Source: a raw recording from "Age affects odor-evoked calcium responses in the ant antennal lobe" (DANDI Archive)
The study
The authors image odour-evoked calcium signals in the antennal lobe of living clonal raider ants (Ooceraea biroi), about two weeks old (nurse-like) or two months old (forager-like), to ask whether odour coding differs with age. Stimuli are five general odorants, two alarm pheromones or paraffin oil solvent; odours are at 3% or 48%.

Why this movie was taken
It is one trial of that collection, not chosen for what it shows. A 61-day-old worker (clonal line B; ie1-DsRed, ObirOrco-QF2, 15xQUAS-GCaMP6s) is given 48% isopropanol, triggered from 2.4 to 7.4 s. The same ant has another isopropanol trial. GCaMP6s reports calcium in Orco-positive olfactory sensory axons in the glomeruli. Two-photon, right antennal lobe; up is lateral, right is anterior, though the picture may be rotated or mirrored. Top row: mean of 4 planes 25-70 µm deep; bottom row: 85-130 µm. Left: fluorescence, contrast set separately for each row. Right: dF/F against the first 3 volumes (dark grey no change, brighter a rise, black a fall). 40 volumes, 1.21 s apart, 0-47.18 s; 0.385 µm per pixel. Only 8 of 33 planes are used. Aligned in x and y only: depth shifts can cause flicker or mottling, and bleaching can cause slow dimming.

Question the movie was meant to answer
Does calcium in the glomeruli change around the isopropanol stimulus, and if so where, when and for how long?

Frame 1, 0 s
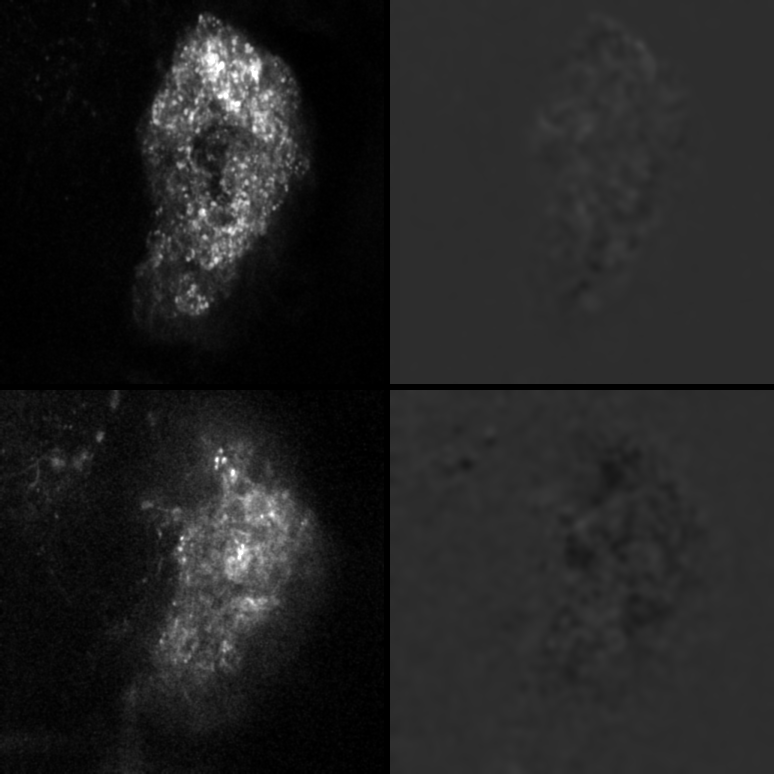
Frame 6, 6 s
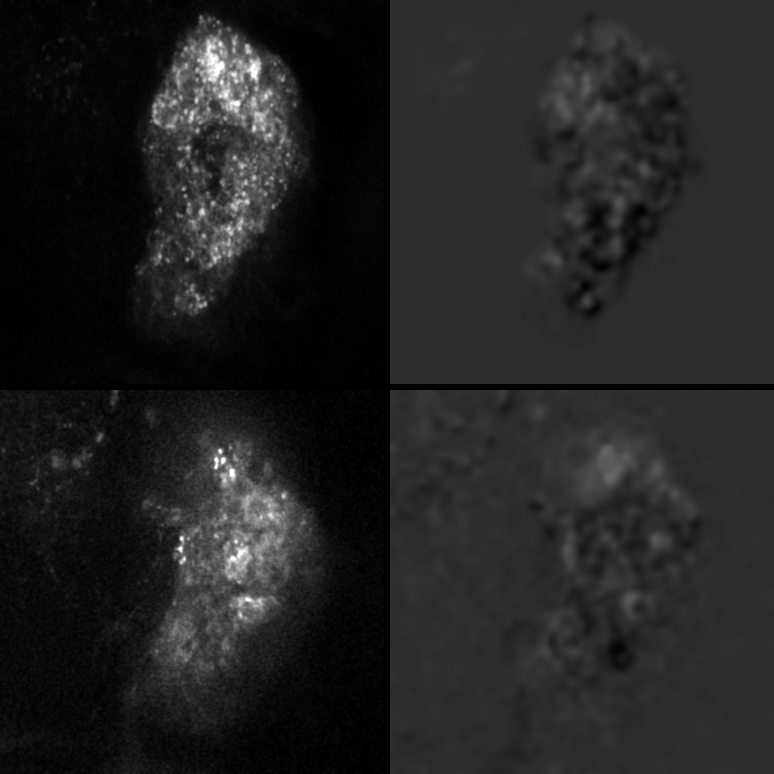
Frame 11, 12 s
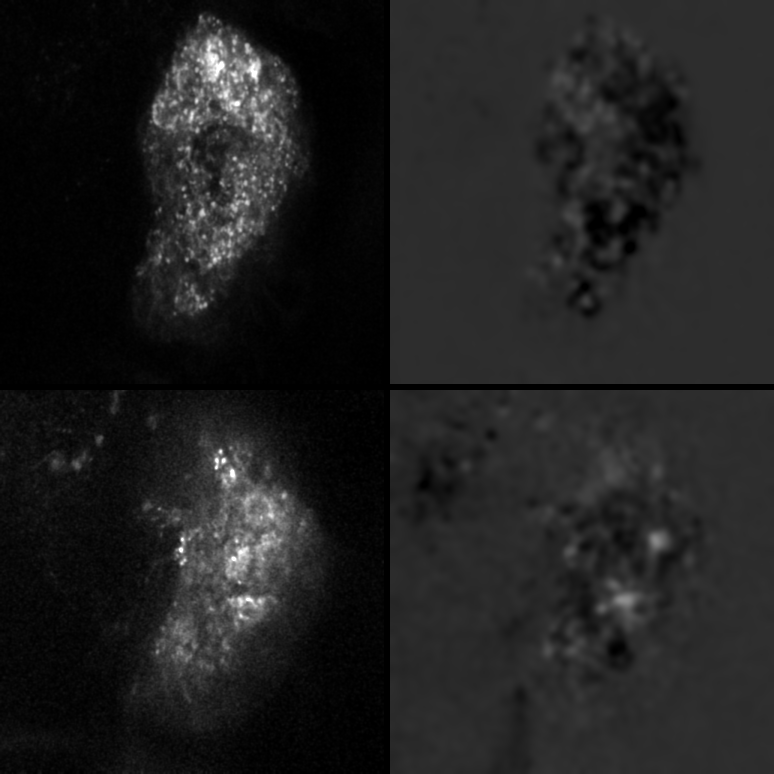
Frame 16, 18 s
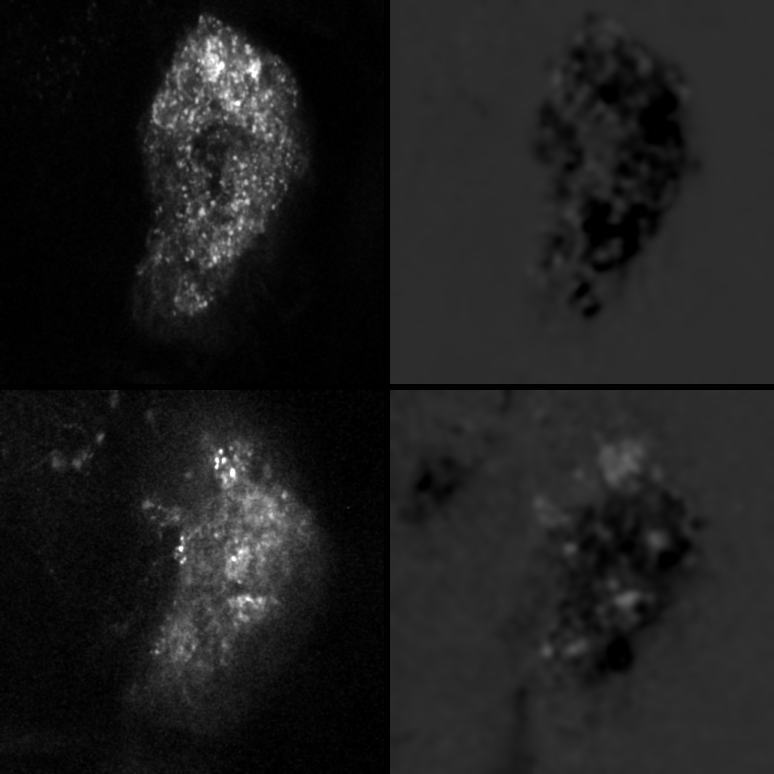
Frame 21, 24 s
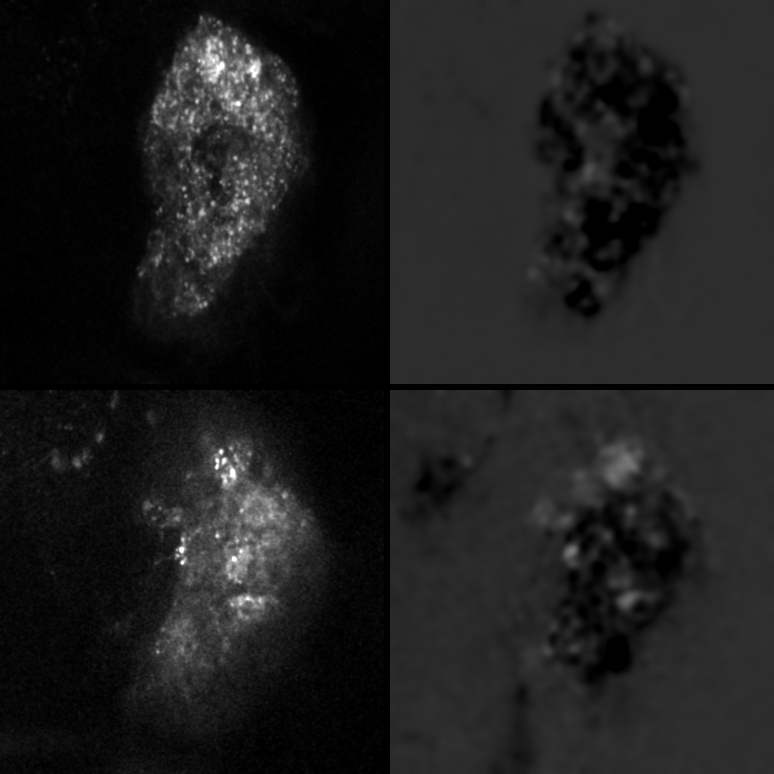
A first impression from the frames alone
Two groups of sensory terminals start together on isopropanol but switch off at different times. Both rises begin at 5-6 s. The shallow patch peaks at about 7 s and is at baseline by about 15 s. The deep focus peaks at about 8 s, takes 6-7 s to halve and reaches baseline only at about 21 s. Earlier notes report that the order repeats in this ant's other isopropanol trial. All terminals carry the same GCaMP6s, so indicator decay alone should not give two durations, although expression level and calcium buffering could contribute. Inference: receptor types differ in sensitivity as the odour thins, or in adaptation, or local presynaptic inhibition cuts one set short. If so, response duration could carry odour information as well as glomerular identity. Shared fading of the shallow planes shortens that patch to an unknown extent.

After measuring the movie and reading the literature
Two ant odour spots differ in response timing
In one ant smelling isopropanol, a deep spot of smell-nerve endings responded about a second after a shallow patch in both of two trials, but once picture fading was corrected the patch switched off sooner in only one of the two.

Against the claim first: once fading is corrected, the shallow patch ends sooner than the deep focus in one of two trials of one ant, and not in the movie where this was reported. The decisive tests (33-plane registration, odour at the antenna, GABA block) could not be run on these files.

Seen: isopropanol raises calcium in a broad shallow patch and in a compact deep focus. Both reappear at matching places in the ant's other isopropanol trial and are absent in its pheromone trial.

They do not start together. The deep focus lags by 1.3 s in this movie and 1.1 s in the repeat, at all levels from 20 to 80% of peak, with or without correction. Scan order could supply about 0.44 s. The simulation shows that fading alone does not make the patch rise early. This is not a rule of depth: other deep spots start from 4.0 to 8.1 s.

The uncorrected endings are as described, about 14 s against more than 20 s. In the main movie the shallow tissue dims by 9-13% while the patch rises by only 15%. The deep time course placed on that dimming reproduces the patch's half-decay and zero crossing, and corrected widths do not differ between 30 and 70% of peak. A different correction leaves about 1 s of extra deep width, and a third reverses the order, so the answer depends on the baseline.

In the repeat, the decay is shared down to about 60% of peak; below that the deep focus holds a tail, making it 1.8 s wider at half-height and 6.9 s wider at 30%. Fading does not explain this. Depth drift, slow clearance of a larger signal, or a neural difference might. A brighter shallow spot is also long, but a bright deep one is short, so signal size alone is not a clean account. Receptor affinity, adaptation and presynaptic inhibition are untested.

Could processing have produced it? Each row averages four planes 15 um apart and aligns them only in x and y, so out-of-focus tissue and depth drift enter both regions, and the patch may pool several glomeruli. Averaging could change tails and dilute the patch; it does not readily create localised rises that repeat. Traces were rebuilt from 8-bit, gamma-compressed frames.

The nearest paper opened, PMC5960692, already shows on, off and prolonged calcium responses by glomerulus and odour in fly receptor axons. Ant projection neurons show phasic and prolonged courses. The source paper notes one slower decline, for 3-hexanone in PGb, and no isopropanol duration comparison that I found. What is left as new is one ant's instance.

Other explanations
1. Receptor affinity as the odour thins, or adaptation: for, the deep tail in 1 of 2 trials; against, no width difference in the other, and a later start is not what higher sensitivity alone predicts. About 25%; untested (no odour meter, no dose series). 2. Presynaptic GABA shortening one set: known in flies (PMC4994068); no evidence here. About 10%; untestable in these files. 3. Indicator or calcium load: the deep dF/F is 3-4 times larger, and large signals can clear slowly (established knowledge); a brighter shallow spot in the replicate is also longer than the patch, 8.1 vs 6.5 s, but a bright deep-left spot is as short, 6.1 s, which is against it. About 25%. 4. Depth drift: deep image correlation falls to about 0.91 in main and 0.94 in replicate, and a deep lateral area rises before the odour. It could shape the tail; not excluded.

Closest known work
Nearest: PMC5960692 (passages opened): Drosophila ORN axons, Orco-driven GCaMP, odour- and glomerulus-specific dynamics with on, off and prolonged classes. Same: compartment, reporter type, durations that differ by glomerulus. Differs: species, 10 s stimuli, six odorants. PMC2841603 (passages opened): Camponotus, phasic to prolonged courses, varying time to maximum; differs: projection neurons. PMC4735300 (passages opened): odorant- and receptor-specific termination kinetics in fly ORNs; differs: spikes. PMC4994068 (passages opened): presynaptic GABA sharpens fly OSN terminals; differs: voltage imaging, 1 s pulses. PMC3499765 (passages opened): OSN dynamics by receptor type; differs: single-sensillum recording. PMC11265976 (opened): same dataset. Left as new: only the instance, a start delay of about 1 s between two isopropanol-responsive regions in one clonal raider ant.

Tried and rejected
Surround ratio: neighbouring shallow tissue fades more than the patch (scale 0.76), so it over-corrects; reported but not used for the verdict. D_mid as a second deep focus: frame-to-frame noise 8-15% with dropouts. Depth as the rule for late starts: rejected, since deep spots in main start anywhere from 4.0 to 8.1 s, and in the replicate shallow spots have a median of 6.6 s against 7.0 s deep. Blob survey in other ants: unmatched regions and some one-frame blobs. Not possible here: 33-plane 3-D registration, odour measurement, GABA block, 3% trials, the third repeat.

